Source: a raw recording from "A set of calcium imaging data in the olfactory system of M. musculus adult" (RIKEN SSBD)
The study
The authors use in vivo two-photon GCaMP imaging in adult mice at several stages of the olfactory system (sensory neurons, their axon terminals, mitral/tufted cells) to compare activity during nasal airflow and during odors at several dilutions.

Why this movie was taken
It is one of many trials pairing an odor (benzaldehyde or valeraldehyde) with periodic or continuous airflow. Here the labels suggest benzaldehyde 1:100 with periodic airflow, one artificial sniff per 0.6 s. The signal is GCaMP (variant not recorded) in mitral/tufted cells, inferred to be dendrites in glomeruli. Both panels show the same 509 x 24 µm strip, 0.66 µm per displayed pixel (enlarged 3x). Top: fluorescence in gray, lightly smoothed. Bottom: dF/F against the mean of 47-52 s, blurred by 4 µm: black no change, red +30%, yellow +80%, white +150% or more, blue -25%, cyan -50%. The 207 frames, each the mean of 3 scans, are 0.106 s apart and cover 47.0-68.8 s of a 76 s recording. Stimulus times are not recorded; odor onset near 54 s is only inferred from sampled trials. No breathing trace, motion correction or bleaching correction; the detector offset is not subtracted.

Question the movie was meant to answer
Does mitral/tufted calcium signal change during sniff-like airflow and odor, and if so where along the strip and with what timing?

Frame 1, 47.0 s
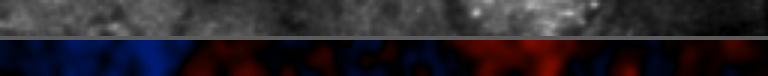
Mitral and tufted cells, the output neurons of the olfactory bulb, are being filmed, probably through their dendritic tufts inside glomeruli. From other work, each glomerulus collects axons of sensory neurons that share one odorant receptor; their glutamate depolarises the tufts, while periglomerular and granule cell inhibition shapes the reply. Calcium entering during depolarisation and spiking brightens GCaMP, which lags the spikes and outlasts them. Airflow alone can pace the bulb: in rats, clean air drawn through the nose brings on a slow bulb rhythm that vanishes when the flow is stopped, probably through mechanosensitive sensory neurons (PMC3027679). The trial asks what an aldehyde adds to that rhythm, and in which glomeruli.

At 47.0 s, well before the inferred odor onset, the output cells differ only slightly from their 47-52 s means. The broad neuropil at one end of the strip sits about 5-10% below its mean, while the brightest patch, with its small intense spots, sits about 8% above; most tissue between them is near baseline. Sharing a sign across tens of micrometres suggests dendrites fluctuating together as glomerular units, perhaps at different phases of the airflow cycle. One moment cannot separate that from spontaneous activity or slight tissue movement, and high resting brightness may reflect more indicator rather than more calcium.

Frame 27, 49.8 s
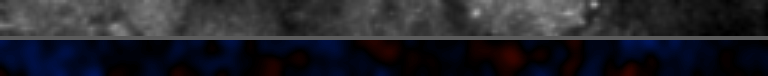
The output neurons already beat with the artificial sniffs, in two opposed groups, before any odor is expected. The end neuropil peaks about 10% above its mean five times, near 47.2, 47.8, 48.4, 49.0 and 49.5 s, and sinks 10-15% below in between. The brightest patch swings by about 8% and peaks roughly half a cycle later. The tissue between follows weakly, by 2-3%, the middle of it in step with the end neuropil.

The period is close to 0.60 s, the programmed sniff interval, so pulsed airflow is the likely pacemaker; recordings from the series made under continuous airflow lack this beat before odor. The bright spots and dark gaps hold their places while whole territories change together, which favours glomerular units with different phases over sideways movement; a rhythmic focus shift remains possible. Airflow input may reach glomeruli at different latencies, with periglomerular inhibition delaying some tufts. The low phases need not mean active inhibition: the reference is a mean that already includes the peaks, so they could simply be calcium clearing between bursts.

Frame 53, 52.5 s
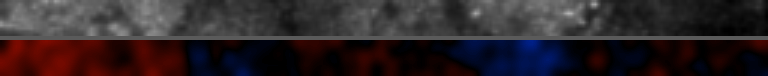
The two groups of output neurons keep alternating once per artificial sniff, with no change in strength. The end neuropil peaks about 10% above its mean near 50.2, 50.8, 51.4 and 52.0 s and is high again at 52.5 s, with lows of 10-15% below at 49.9, 50.5, 51.1, 51.7 and 52.3 s. The brightest patch does nearly the opposite, between about 7% below and 8% above. Such regularity over nine cycles fits paced sensory input better than spontaneous bursting, which would vary in interval and size.

The patch changes as one block about 65-80 µm wide, a plausible glomerulus. The end territory spans about 120 µm and is crossed by a dim seam, so it may be two glomeruli sharing a phase. The middle tissue keeps the end territory's phase but swings only 2-3%, perhaps because it receives weaker airflow drive. The latest swing does not exceed earlier ones, so no added odor response is visible yet.

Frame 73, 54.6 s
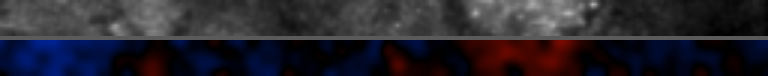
The output neurons keep their opposed sniff rhythm until the last moment, when one glomerulus breaks step. The end neuropil is high at 52.5-52.6, 53.2, 53.8 and 54.3-54.4 s and low in between, as in earlier cycles. The brightest patch opposes it, twice reaching about 14% rather than its usual 8%. Landmarks stay put, so sideways breathing movement is unlikely, but a rhythmic focus shift is not excluded.

The end territory behaves as two glomeruli divided by its seam. The inner part peaks on average about 0.03 s later than the outer, too little to separate slower input from local inhibition. At 54.6 s they part clearly: the outer tufts fall to about 10% below their mean on schedule, while the inner tufts, due for the same trough, stay at baseline. That is about 10% more calcium than the preceding rhythm predicts, beyond any earlier departure.

This lies just past the inferred odor onset, so the inner glomerulus is probably the first to receive odor-driven input. The other territories still follow the airflow pattern.

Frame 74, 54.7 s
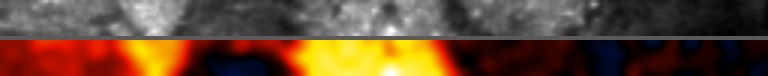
The output neurons of two glomerular territories fire strongly and almost together within one 0.1 s frame, the first large change beyond the airflow swings and probably the first odor-carrying sniff. The middle tissue, which stirred only weakly before, jumps from baseline to about 90% above its mean across roughly 100 µm, and a spot within it reaches about 150%. The inner part of the end territory, which had already missed its trough, reaches about 60%, and 75% in its core. The outer part goes from about 10% below to 20% above, supporting two separate glomeruli.

By the 0.6 s rhythm the end territory should still be at a low, so airflow pacing alone explains this poorly. The aldehyde probably activates receptors feeding these glomeruli, whose sensory axons then depolarise the tufts. The brightest airflow-responsive patch stays near baseline, as do the gap between the activated territories and the dim opposite end, so the drive is uneven across glomeruli at this moment. A sudden focus shift remains possible; repetition on later sniffs would argue against it.

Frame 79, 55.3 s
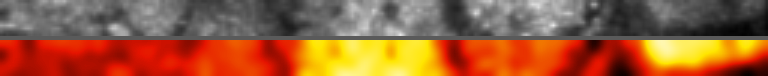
The aldehyde response, as it probably is, recruits output neurons in sequence, so nearly the whole strip joins within about 0.4 s. The middle glomerular tissue reaches the 150% ceiling of the scale in places by 54.8 s, as the outer end territory nears 90% and a previously quiet glomerulus at the dim opposite end switches on abruptly. The brightest patch climbs from 54.9 s to about 50% at 55.1 s. The gap between the inner end and middle territories rises clearly only at 55.1 s, reaching 30-40%. Glomeruli therefore differ in latency and strength rather than in whether they respond.

Decay differs too: the end territory falls to about 25% by 55.3 s and the middle to about 85%, while the brightest part of the opposite end stays near 100%. Receptor affinity probably sets early or late sensory input, with periglomerular inhibition delaying or truncating tuft firing. The gap rises while its neighbours fall, so it is not their scattered light. Staggered onsets with fixed landmarks weaken a single focus shift, but repetition with later sniffs is still untested.

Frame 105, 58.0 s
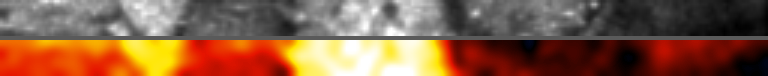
The output neurons settle into a repeating odor response, one burst per artificial sniff, in which each glomerulus adds its own gain and phase. The middle tufts reach about 145% or more, near the top of the scale, at 55.5, 56.1, 56.6, 57.3 and 57.9 s, and fall to about 60-70% between bursts. The end territory keeps the same phase, its inner part swinging between roughly 25 and 90%, its outer part between zero and 50-60%, which further supports two glomeruli. Bursts repeating every 0.6 s argue against a single focus shift.

The gap is probably another glomerulus: it peaks about 0.3 s after the middle, when its neighbours are low, and its peaks grow from about 58% at 55.8 s to 70% at 57.6 s. Later input or inhibition could delay it.

The opposite end behaves differently, its successive peaks shrinking from 58 to 44, 32 and about 20%. Because the middle stays driven, fading odor alone is unlikely. Receptor adaptation or presynaptic inhibition could contribute, and so could adaptation within the bulb: mitral and tufted tufts can weaken over repeated odor presentations while sensory terminals stay steady (PMC8474650).

The airflow-responsive patch also gains: it swings between about 5-15 and 30-36%, well above its pre-odor range of 8% either side, so the odor adds excitation there too, later in the sniff.

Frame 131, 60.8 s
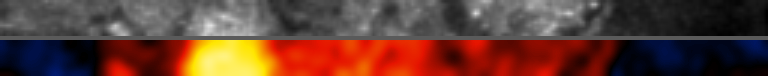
The glomeruli fire in two opposed sniff phases, and the late phase belongs increasingly to the glomerulus first taken for a gap. Its tufts peak once per sniff at about 78% at 58.2 s, 85% at 59.4 and 60.0 s, and 96% at 60.8 s, with lows near 35-40%. The middle tufts meanwhile reach about 140% and the inner end tufts 85-90% at 58.5, 59.1, 59.7 and 60.3 s, barely weaker than before. A peak that grows while its neighbours fade is not their scattered light. Late receptor input, or release from inhibition, could cause the delay; the movie cannot tell which.

The odor drive persists steadily to 60.3 s, but the last fall is different. At 60.8 s the middle tufts are at about 33%, against 55-60% in previous troughs, and the inner end tufts at about 12%, against 25-30%. The late-phase peak at that moment is the largest so far, so loss of drive in the early group and relief of the late group may go together. The airflow-responsive patch keeps its raised swing, between about 2 and 33%.

The opposite end loses its sniff pulses by about 59.5 s and sits 1-3% below baseline while the rest still cycles, consistent with adaptation or inhibition specific to that glomerulus.

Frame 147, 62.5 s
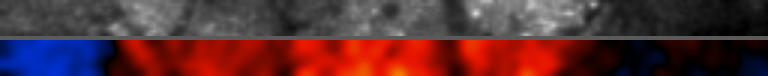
The main odor response ends abruptly: the early-phase output neurons miss one whole sniff and return with a different balance. A burst due near 60.9 s is absent in the end territory, whose inner tufts sink from about 12% above to 10% below their mean by 61.3 s; the middle tufts only rise from 33 to 45%. Ten large bursts at 0.6 s spacing have passed since 54.7 s, and a repeat trial loses the same sniff, so the odor supply probably stopped after about 6 s. The airflow-responsive patch still peaks on time at 61.3, 61.8 and 62.4 s, so airflow probably continued. Inhibition built up by the odor, or a brief loss of receptor sensitivity, could silence the early group for that sniff.

Bursts resume at 61.5-61.6 s. The inner end tufts reach about 49% and then 63% at 62.1 s, above their pre-odor 10%, while the middle peaks at 69 and then 50%. The outer end tufts pulse in time but stay below baseline, from about 3-6% below at highs to 20% below at lows.

The late-phase glomerulus holds a prolonged peak past 61.0 s, falls to about 37%, then joins the early group, peaking at 61.5 and 62.0 s, so removing the odor also removes its delay. The opposite end regains small pulses of 7-9%. The airflow-responsive patch still swings from about zero to 26%, slightly above its pre-odor range.

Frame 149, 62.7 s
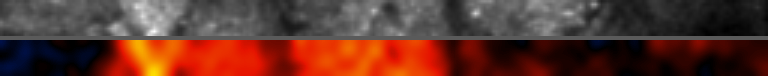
The next sniff-timed burst reaches the end territory, and its inner glomerulus again takes the larger share. The inner tufts stay near 15% above their mean until 62.6 s, then climb within about 0.1 s to about 50%, and to 65-80% along a wedge-shaped core. That core probably reflects tufts with stronger input or less inhibition. The outer tufts rise together with them, but only from about 16-18% below to near baseline, so they still receive the rhythm, with little net gain. The rise comes about 0.6 s after the previous one, as sniff pacing predicts.

The airflow-responsive patch falls from about 26% to 7%, keeping its opposed phase. The middle tufts rise only from about 30 to 39%, with the inner tufts, so their calcium does not clear between these sniffs; lingering odor drive, continued firing or slow GCaMP decay could explain that. The former gap starts rising at 62.6 s, one frame before the inner glomerulus, so it still leads its neighbour rather than trailing it as it did during the strong response.

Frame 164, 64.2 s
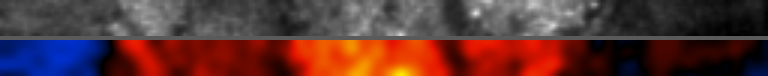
The output neurons keep following each sniff, but the middle tufts lose a clear phase of their own. The inner end tufts cycle hard, peaking at about 70-73% at 62.8, 63.4 and 63.9 s, and 90-95% in their core, with lows of 16-26% between. Peak size hardly changes, although the strong odor-period bursts have stopped, so this is best read as a lasting after-response: the airflow rhythm is amplified several-fold over its pre-odor size. Residual odor in the airway, sensitised receptors or easing inhibition could all sustain it.

The middle tufts hold at about 30-47%, with a small spot near 80%. Their swing with the inner tufts shrinks to a few percent and an extra small peak appears at 63.7 s, when the inner tufts are low, as if two inputs of opposite phase were now nearly balanced. The inner tufts shed most of each burst within about 0.3 s, so slow GCaMP decay is an unlikely cause of the middle's plateau; sustained input or continued firing fits better.

The airflow-responsive patch keeps its opposed phase, near baseline at 63.9 s and about 24% at 64.2 s. The outer end tufts reach only baseline at highs and sink to about 17% below, still probably suppressed. The former gap keeps fading, its peaks falling from about 36 to 26%, in step with the inner glomerulus.

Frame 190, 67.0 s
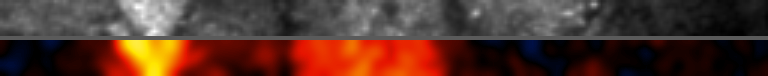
The output neurons hold a stable sniff-locked pattern, except that the middle tufts settle into the opposite phase. The inner end tufts peak at about 65-74% on every sniff, up to 95% in their core, and fall to 16-20% between, so their after-response lasts well beyond the strong odor bursts. The outer tufts rise with them from about 15-20% below only to baseline, or a few percent above.

The middle tufts now peak when the inner tufts are low. Their swing grows from about 46-51% at 64.4-64.9 s to 56% at 66.0 and 66.7 s, with lows of 35-38% at the inner peaks. They share the phase of the airflow-responsive patch, having fired with the end territory throughout the strong response. Lateral inhibition from glomeruli active early in the sniff, or a slower sensory input unmasked as the faster one fades, could produce this. The switch is not a fixed property of the odor: in a repeat trial the middle tufts kept the end territory's phase.

The patch alternates between about zero and 20-27%, its mean still some 10% above the pre-odor level. The former gap fades to about 10%, with almost no rhythm left. The opposite end pulses weakly, between about 3% below and 7-10% above its mean.

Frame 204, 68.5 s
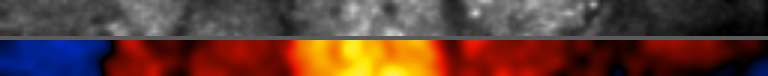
The output neurons still alternate sniff by sniff between two opposed glomerular groups, and the middle tufts take a full part in it. They reach about 58-67% above their mean at 67.2, 67.8 and 68.5 s, when the inner end tufts are down to 15-20%. They sink to about 35% at 67.0, 67.5 and 68.2 s, when the inner tufts peak at 65-70%, and 80-90% in their core. The inner tufts lose most of that excess within about 0.3 s, so firing there probably stops sharply after each burst. The middle's raised floor suggests input persists between sniffs.

The airflow-responsive patch swings with the middle, from about zero to 20%, and the outer end tufts from a few percent above baseline to 15% below. The former gap, nearly flat shortly before, now pulses weakly in the middle's phase, reaching 17-21%.

Different input latencies or lateral inhibition could set these phases. The raised activity has now lasted some 8 s beyond the last strong odor burst near 60.3 s, so it is an after-response in the output neurons; without stimulus times, traces of odor left in the airway and altered excitability look alike.

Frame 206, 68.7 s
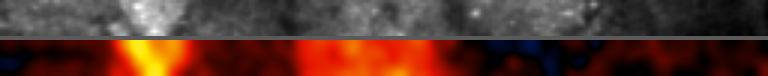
The output neurons hand activity from one sniff phase to the other within about 0.2 s. As the inner end tufts climb from about 15% above their mean to 34 and then 63%, the middle tufts fall from about 67 to 52 and 37%. This high follows the one at 68.2 s by about 0.5-0.6 s, one sniff, and the wedge-shaped core seen in earlier bursts is again the strongest part, above 80%. That repeat suggests a stable subset of tufts with stronger input or weaker inhibition.

The outer end tufts rise in step, from about 15% below to a few percent above baseline, so both end glomeruli probably receive the same timed drive with different gain. The airflow-responsive patch drops from about 20% to baseline, and the former gap weakens with the middle, supporting its shared phase.

Rise and fall overlap, so lateral inhibition of the middle and simple calcium clearance after its burst both fit. The rhythm continues, with gain left over from the odor period clearest in the inner and middle glomeruli.

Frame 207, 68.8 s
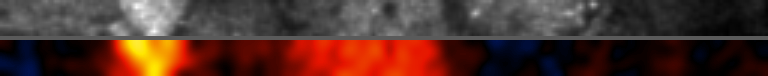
The output neurons hold the sniff phase they had just entered, with no new event in this last 0.1 s. The inner end tufts stay near their peak, about 60% above their mean and 80% along the wedge-shaped core, so the steep rise has levelled off; calcium entry and clearance are probably close to balance there. The middle tufts remain low at about 32%, and the airflow-responsive patch stays at or slightly below baseline, so the two groups are still opposed.

The opposite end slips from about 5% above its mean to 2%, having been near 10% one frame earlier. This is small, but it fits the weak 0.6 s pulse that glomerulus has shown since 61.4 s, so it is probably the falling side of another sniff response rather than inhibition. The outer end tufts sit at baseline, too small a change to call the start of their next fall.

The record stops before the inner tufts' expected decline, so this final sniff cannot show whether the middle tufts recover as the inner burst ends.

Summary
Mitral and tufted cells receive sensory input in glomeruli, where local inhibition shapes their firing; GCaMP reports the resulting calcium. Before odor (47.0-54.6 s), the end territory swings by about 12% and the brightest patch by about 8%, half a cycle apart, at 0.60 s per cycle. The inner end glomerulus departs first, at 54.6 s; at 54.7 s the middle tissue jumps to about 90% and the inner end to 60%. The opposite end, the patch and the late-phase glomerulus, first taken for a gap, join by 55.1 s. Ten strong bursts follow, one per sniff, to 60.3 s. The middle and end peak together; the late-phase glomerulus and the patch peak about 0.3 s later. Then the strong response stops: the burst due near 60.9 s is missing from the end territory and nearly so from the middle, while the late-phase glomerulus shows its largest peak (96%, 60.8 s). A weaker after-response lasts to the end: the inner end tufts pulse to about 70%, the middle stays at 30-65%, and the outer end tufts barely reach baseline. Sensory latency, lateral inhibition and adaptation probably produce this diversity, but none was measured.

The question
Yes: calcium changes in glomerulus-sized territories, with both airflow and odor. Airflow very probably drives the 0.60 s rhythm before 54.6 s, since recordings under continuous airflow lack it before odor. The probable odor effect begins at 54.6-54.7 s, strongest in the middle and inner end, spreads along most of the strip within about 0.4 s, and loses its strong drive after 60.3 s. A repeat benzaldehyde trial shows the same onset, ten bursts and missed sniff, so these events are tied to the stimulus. The brightest patch also gains, by about 20% during odor and 10% afterwards. Without recorded airflow or odor times or blank trials, odor causation stays inferred. No sideways displacement was found, but focus shifts are not excluded. The middle reaches the top of the scale, and the unsubtracted detector offset makes percentages unreliable for comparing dim and bright glomeruli.

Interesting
1. The early-phase glomeruli skip a whole sniff as the strong response ends, while the patch keeps time and the late-phase glomerulus peaks highest. Built-up inhibition may silence the early group and release the late one. The event is clear and repeated; its cause is unknown. Image sensory terminals with tufts across odor offset, and silence periglomerular cells.

2. The middle tufts fire with the inner end glomerulus through the odor bursts and until about 63 s, then drift into opposition by about 64.5 s, growing through 68.5 s. A slower input may be unmasked, or lateral inhibition may delay them. The repeat trial shows no such switch, so it may depend on the animal's state or a small change of focal plane. Collect more repeats with airflow and focus recorded.

3. The opposite end peaks near 75% (above 120% in its brightest part) at 55.0 s, weakens sniff by sniff to baseline by about 59.5 s, and regains small pulses only at 61.4 s. Receptors may adapt, terminals may be inhibited, or the bulb itself may adapt, as tufts can weaken while terminals stay steady (PMC8474650). The decline is convincing, and the repeat trial shows a slower, less complete one. Compare terminal and tuft calcium across dilutions, with GABA-B receptors blocked.

4. After the odor bursts the outer end tufts sink to about 20-25% below their mean and lose their positive peaks, while the adjoining inner tufts gain. The outer level then recovers slowly, which bleaching would not do, and the repeat trial agrees. Suppression by neighbours is likely but unproven; activate the inner glomerulus optogenetically under airflow alone.

